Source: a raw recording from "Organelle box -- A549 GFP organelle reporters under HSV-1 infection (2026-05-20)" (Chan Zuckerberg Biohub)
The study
Live A549 human lung adenocarcinoma cells, each well carrying one GFP-tagged organelle marker, were left uninfected or given mCherry-tagged herpes simplex virus 1 (HSV-1) at MOI 3 and imaged on a spinning-disk confocal.

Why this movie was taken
It is one of 16 fields from infected well B2, part of a collection for comparing organelles with and without infection; 9 uninfected fields of the same marker come from well A2. Nobody chose it for what it shows. Four panels show one field: top left, GFP-tagged GOLGA2, a Golgi marker (maximum projection, which may not span the cells' whole depth); top right, label-free phase reconstructed from brightfield (one plane); bottom left, the virus's mCherry, which fills infected cells (one plane); bottom right, Hoechst, DNA (one plane). There are 8 frames, at 0, 3, 6, 9, 12, 15, 18 and 21 h after virus was added; 0.349 µm per pixel. Fluorescence is shown at fixed contrast with gamma 0.7, and the brightest parts can saturate. Bleaching, drift and focus are uncorrected. Cells can move, divide or detach unseen between frames. Fields of one well may overlap and are not independent replicates.

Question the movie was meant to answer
Do the Golgi marker, cell shape, nuclear DNA stain and viral mCherry signal change over 21 h after virus is added, and if so when and in which cells?

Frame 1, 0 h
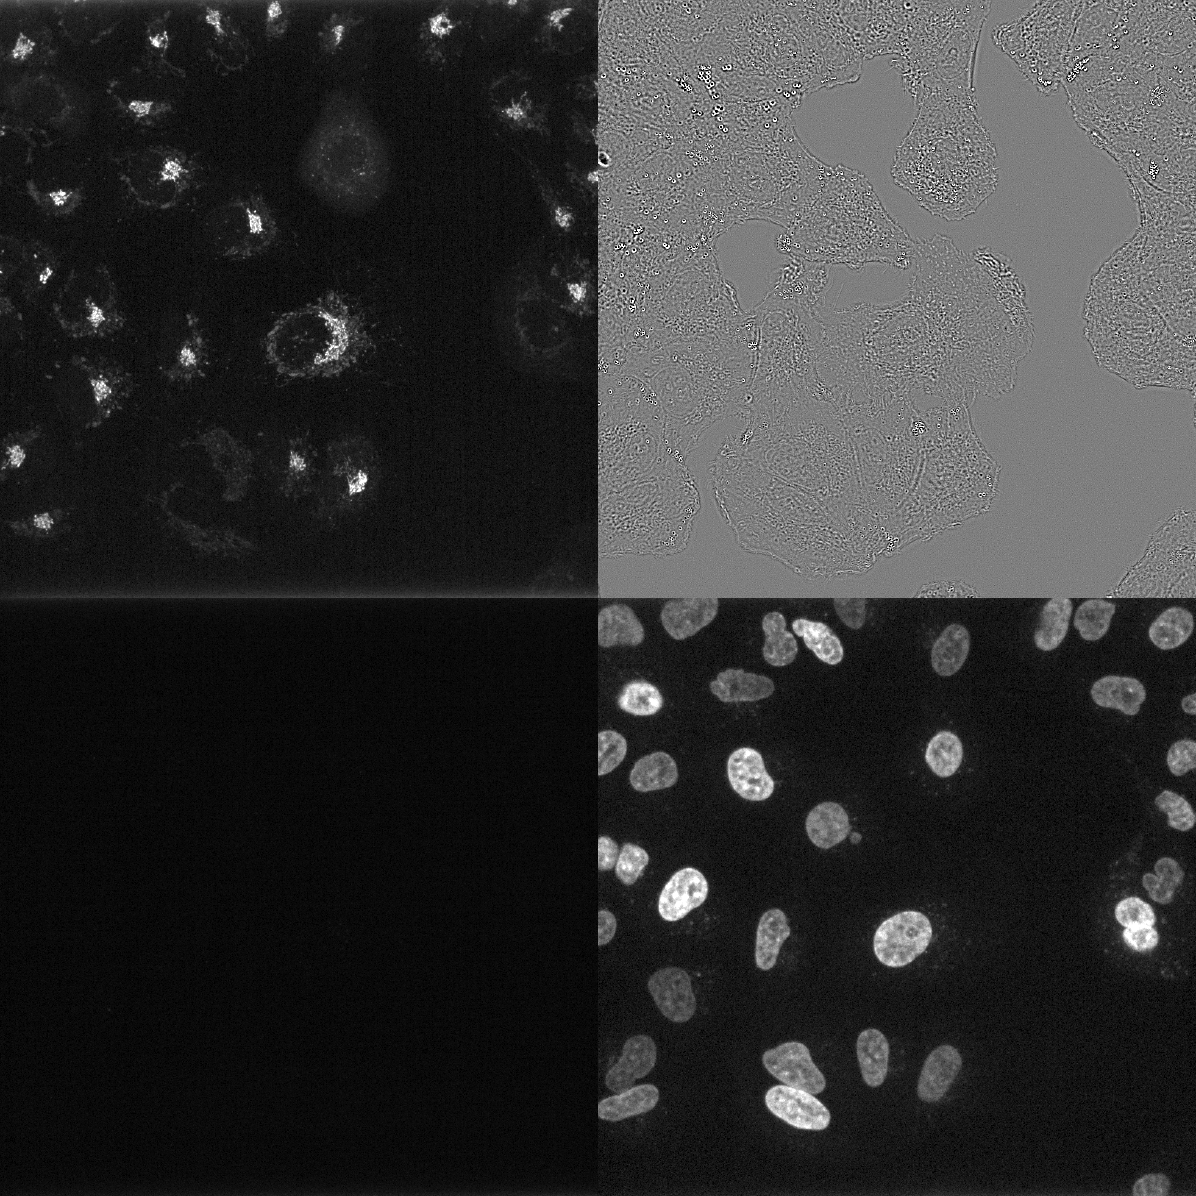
These are A549 lung epithelial cells, growing as spread, mostly joined islands with free edges facing bare substrate. GOLGA2 (GM130) is a cis-Golgi matrix protein that helps tether and link the stacks. In interphase, dynein normally gathers the stacks along microtubules near the centrosome, and most cells here show that arrangement: a compact, bright GOLGA2 cluster beside one face of the nucleus.

The baseline is already uneven. One cell with a large nucleus has its Golgi spread as an arc and ring around it, another holds mostly diffuse GFP with a few specks, and a few show only faint, scattered marker. These differences probably reflect expression level and cell state, so loose Golgi alone cannot be read as infection.

Hoechst shows interphase nuclei with textured chromatin and dark gaps, probably nucleoli. Staining varies between cells, some nuclei are lobed, and one has a small DNA body beside it, perhaps a micronucleus.

HSV-1 is known to replicate its DNA in the nucleus, and its capsids later acquire their envelope at trans-Golgi and endosomal membranes, so nucleus and Golgi are both likely targets. No cell shows mCherry above background yet, as expected before viral genes are expressed; this cannot tell us which cells virus has reached.

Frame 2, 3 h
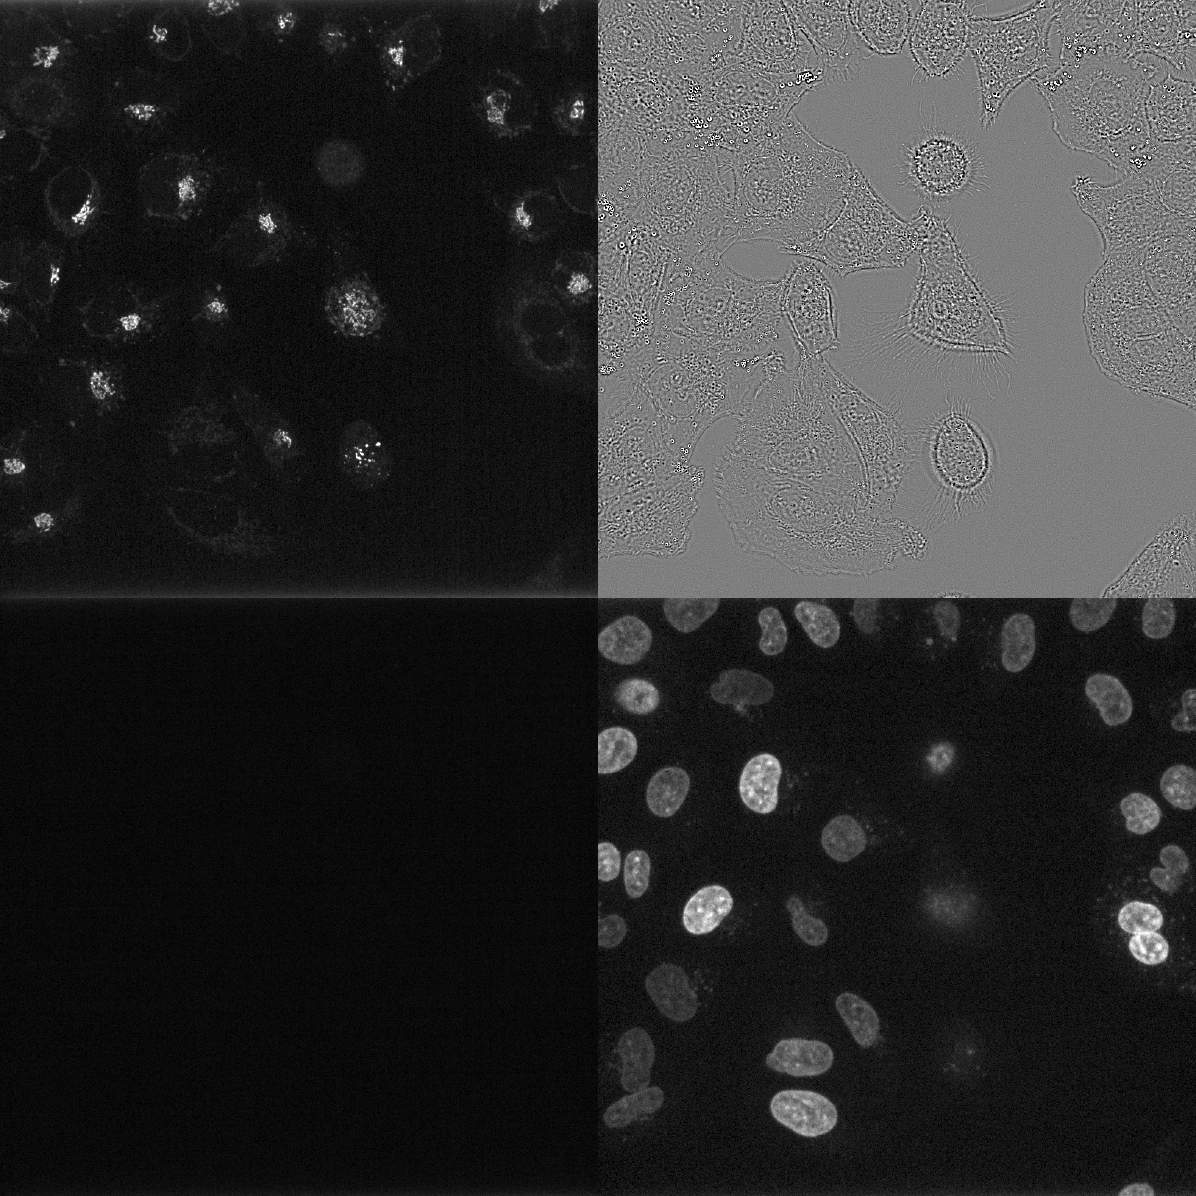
Cells at the free edge are pulling in while most of the island stays spread. The teardrop cell with diffuse GOLGA2 and another edge cell have rounded up, and the large-nucleus cell has contracted to a polygon. All three are fringed with retraction fibres, thin membrane tethers left at old adhesions, so the cells shrank inward from attached margins, probably by actomyosin contraction and adhesion loss.

Their Golgi changes too: the large cell's ring and arc is now a ball of specks, and the second rounded cell's compact cluster has become scattered bright spots. Rounding probably repacks the Golgi, though real fragmentation is possible. Most neighbours keep compact clusters.

The teardrop cell's DNA is smaller and irregular; in the other two, Hoechst is dim and blurred, probably because the nuclei rose out of the plane. Mitotic entry, early HSV-1 rounding and stress all fit. A barely detectable mCherry haze over the teardrop cell may be its first viral expression; the second rounded cell has none above background.

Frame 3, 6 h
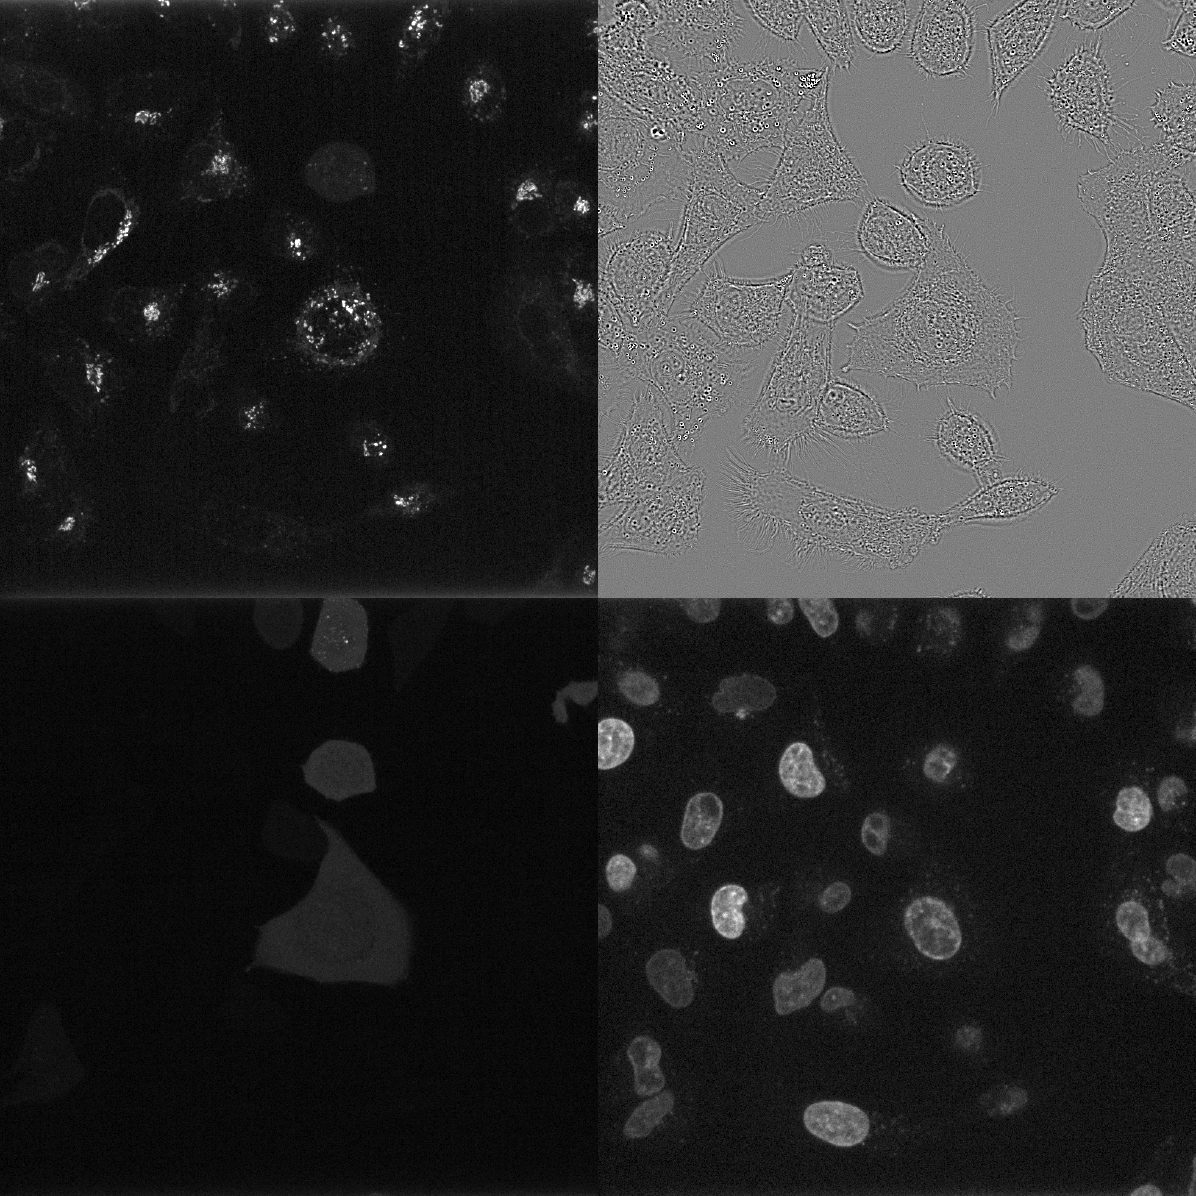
Viral gene expression becomes detectable in this interval: mCherry now fills the large-nucleus cell, the diffuse-GOLGA2 cell and several others, while some remain faint or dark. Uneven virus dose and timing of expression probably explain the spread.

The large cell has flattened again with a single nucleus, so its 3 h rounding was reversible. Its GOLGA2 remains in specks around the nucleus, suggesting truly dispersed Golgi, though it began loose. Its Hoechst now forms a rim and strands. The rounded diffuse-GOLGA2 cell and a newly contracted, faintly mCherry-positive neighbour have dark nuclear voids. HSV-1 replication compartments are known to displace host chromatin this way (PMC6832731), but enlarged nucleoli could look similar; one island nucleus has a void without clear mCherry.

The other rounded cell has probably divided: two small, joined cells occupy its place, each with a GOLGA2 cluster and no clear mCherry. That favours mitosis there at 3 h. Golgi breakup also begins: several contracted, mCherry-positive cells along the upper island edge now hold scattered specks instead of one cluster, while many dark island cells keep theirs compact.

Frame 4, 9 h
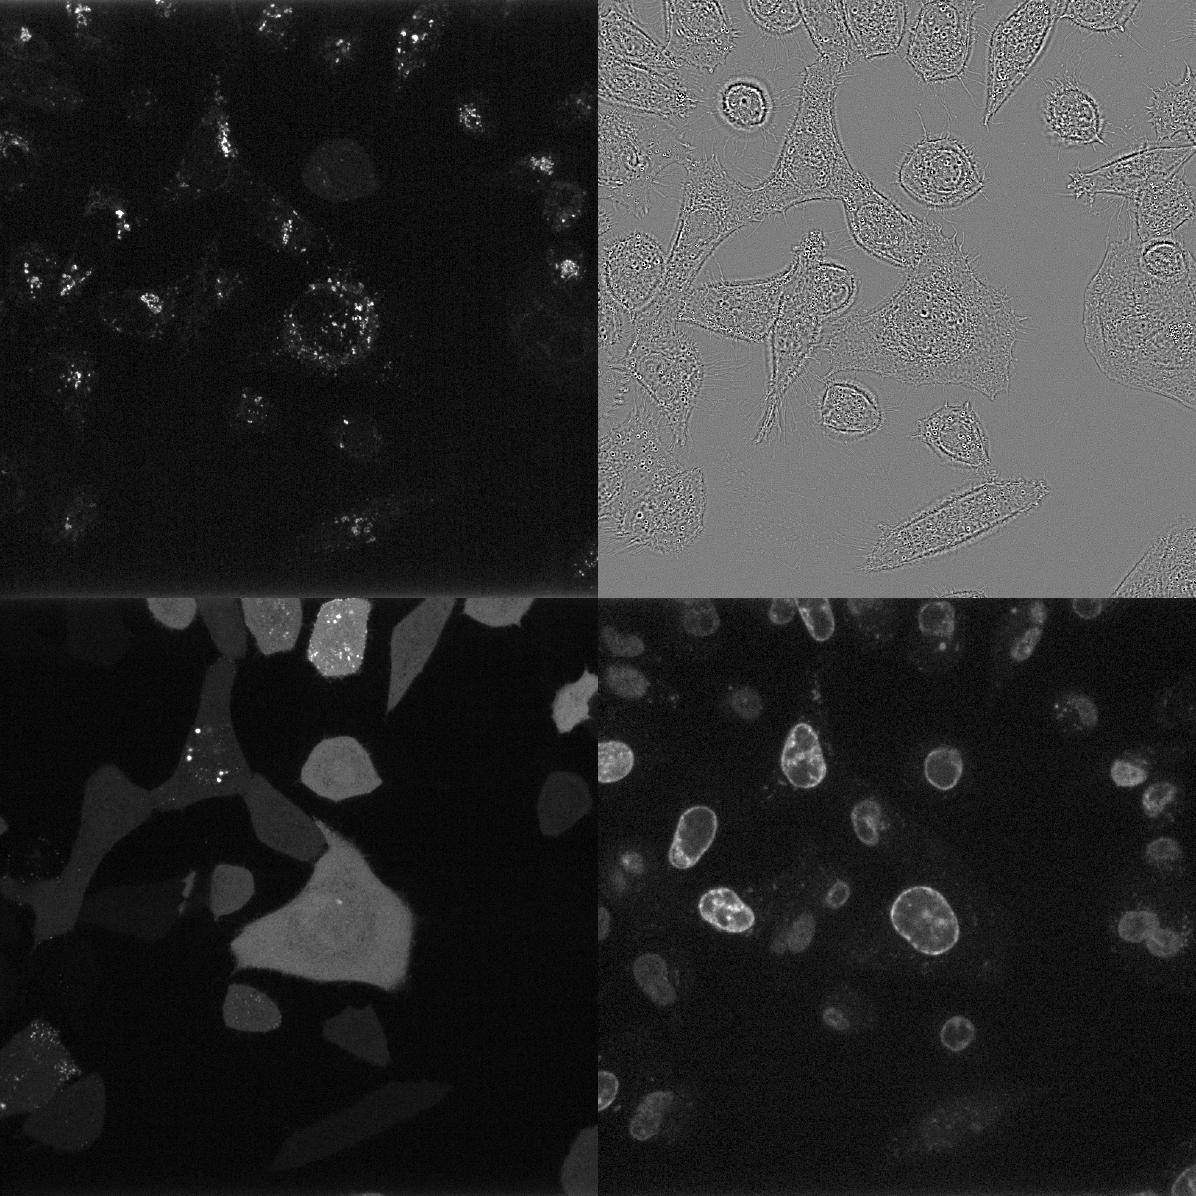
Infection is now widespread: mCherry brightens strongly in the cells that led at 6 h and appears faintly in many neighbours, including both presumed daughter cells, so most of these cells were probably infected together but express viral genes at different rates. The bright puncta in some cells could be mCherry aggregates or lysosomal material.

Infected nuclei are being reorganised. The large cell's nucleus has grown, with Hoechst pushed into a rim and a few clumps around a dark interior, and the diffuse-GOLGA2 cell's nucleus is now a rim. Similar rims in dimmer cells strengthen the case for expanding replication compartments displacing host chromatin over enlarged nucleoli.

Golgi responses differ. The upper daughter's GOLGA2 cluster has shrunk to a speck plus haze, and other clusters loosen, yet several mCherry-positive cells keep tight ones. Shape also varies: the contracted neighbour has lengthened, while one island cell without clear mCherry has rounded. The broad lower cell is no longer identifiable; it may have moved or detached.

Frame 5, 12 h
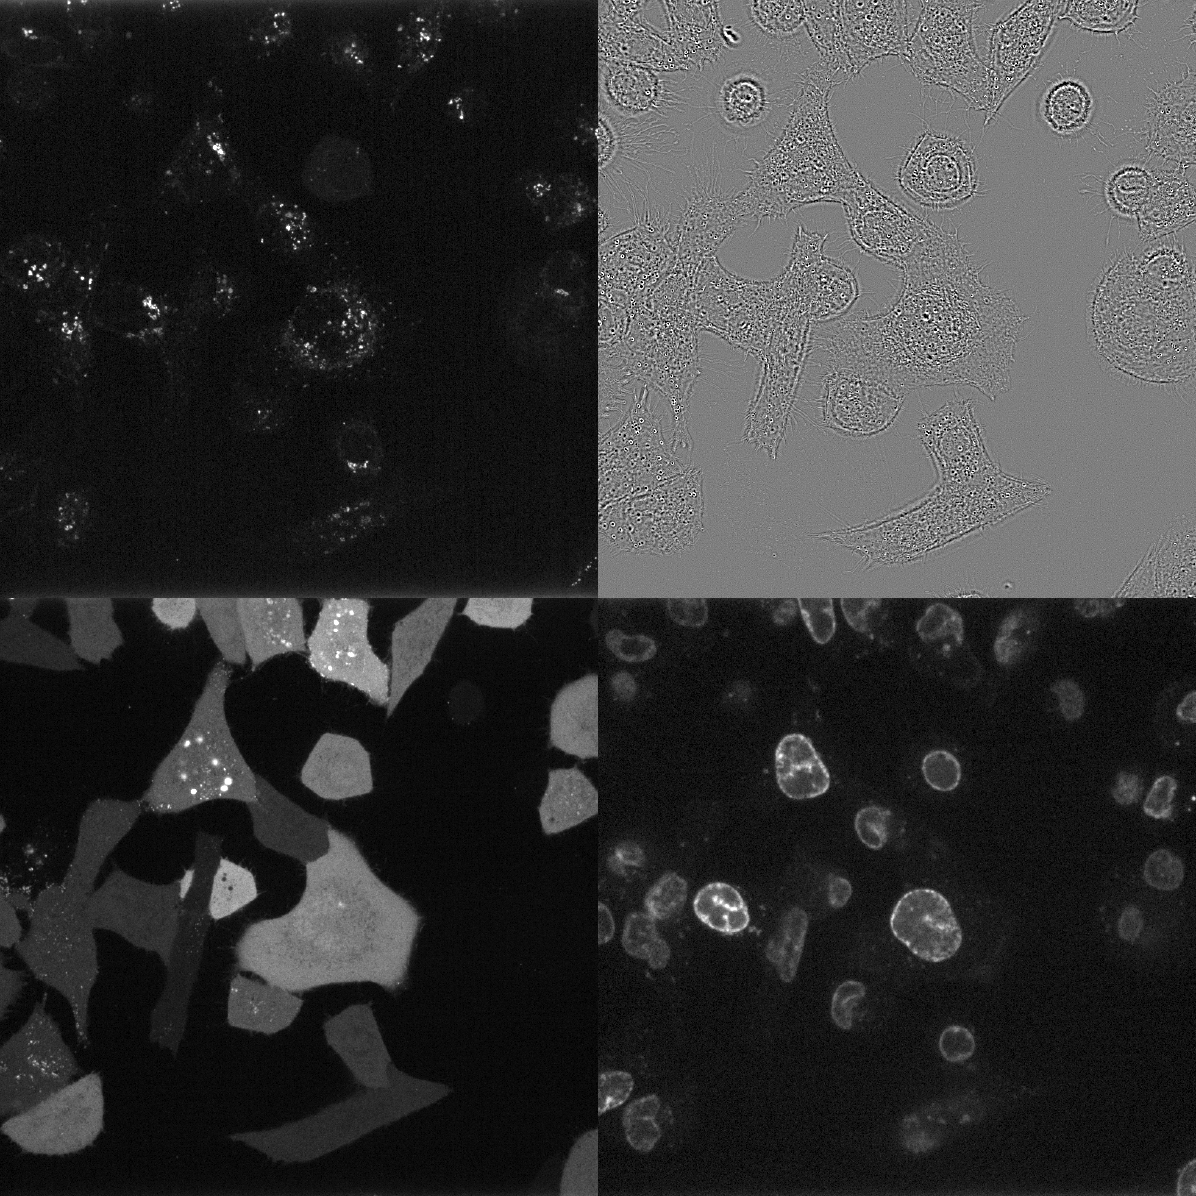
Viral expression is now catching up in the slower cells while the early leaders slow down. The large cell's mCherry still rises by about half, but it rises about fourfold in the triangular island cell and in the small cell beside the large one, which now has dark, probably vacuolar holes; both presumed daughters brighten by smaller amounts. In the triangular cell the puncta are larger, favouring growing aggregates or lysosomal accumulation.

Nuclear remodelling spreads with it. The triangular cell's nucleus has swollen and its chromatin is drawn into a rim and strands, as expected if replication compartments are expanding. The large nucleus is still growing, though more slowly than between 6 and 9 h.

GOLGA2 clusters loosen into coarse specks in the cell linking these two, but the upper daughter has regained a small cluster on the opposite side of its nucleus, so its 9 h shrinkage was not lasting loss.

Shape does not track viral signal: the daughters spread, while one cell rounds with barely detectable mCherry and the previously rounded island cell stays dark. Rounding may therefore precede strong expression or reflect stress.

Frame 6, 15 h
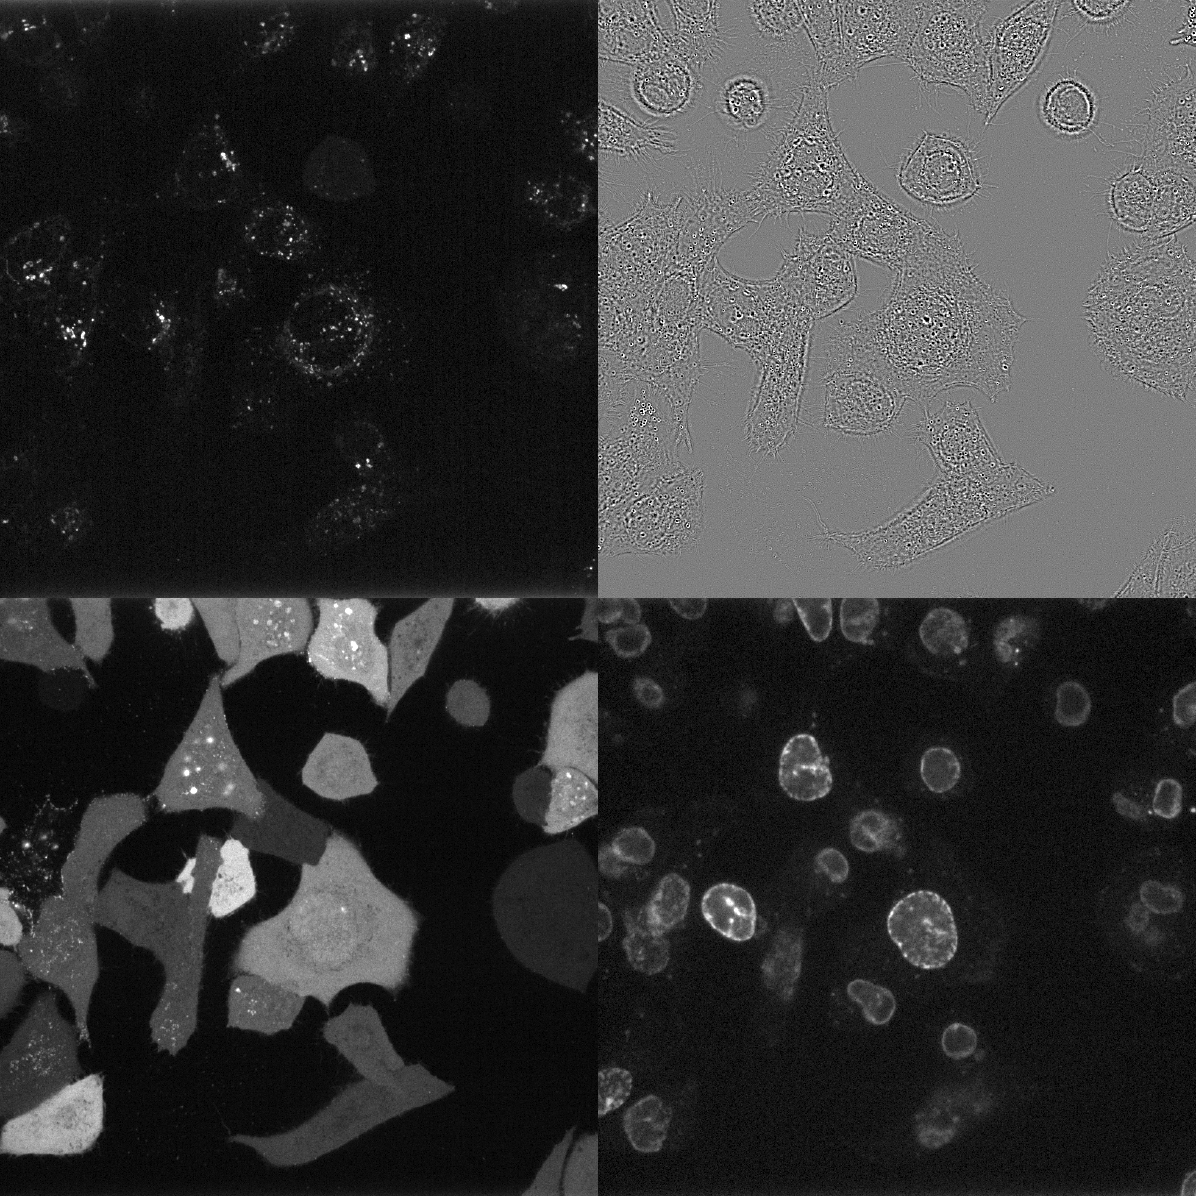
Viral expression is now reaching the late cells while the early ones plateau. The rounded cell with barely detectable mCherry at 12 h is about tenfold brighter, and its nucleus now shows a sharper Hoechst rim, though it may also have shifted into the plane. One island cell already round at 12 h also turns faintly positive. Both support rounding before strong expression. The broad, spread cell turns dimly positive too, while the large and diffuse-GOLGA2 cells change little. A second rounded island cell stays dark with faint Hoechst, so stress or death remains possible there.

Golgi loosening progresses without tracking mCherry: the dim linking cell's coarse specks now encircle its nucleus, and compact clusters shrink or break up in the triangular cell, the upper daughter and the cell with the bright, rimmed nucleus. Infection stage, rather than viral protein amount, may set dispersal, perhaps through altered microtubules or linkage between stacks. Uninfected cells imaged on the same schedule keep compact, bright clusters, so bleaching is not the main cause.

A compact cluster within the broad cell's outline probably belongs to a neighbour that rounded up against it at 9 h. Three nuclei now lie under one mCherry outline, so the two cells overlap or have fused.

The large nucleus is still swelling.

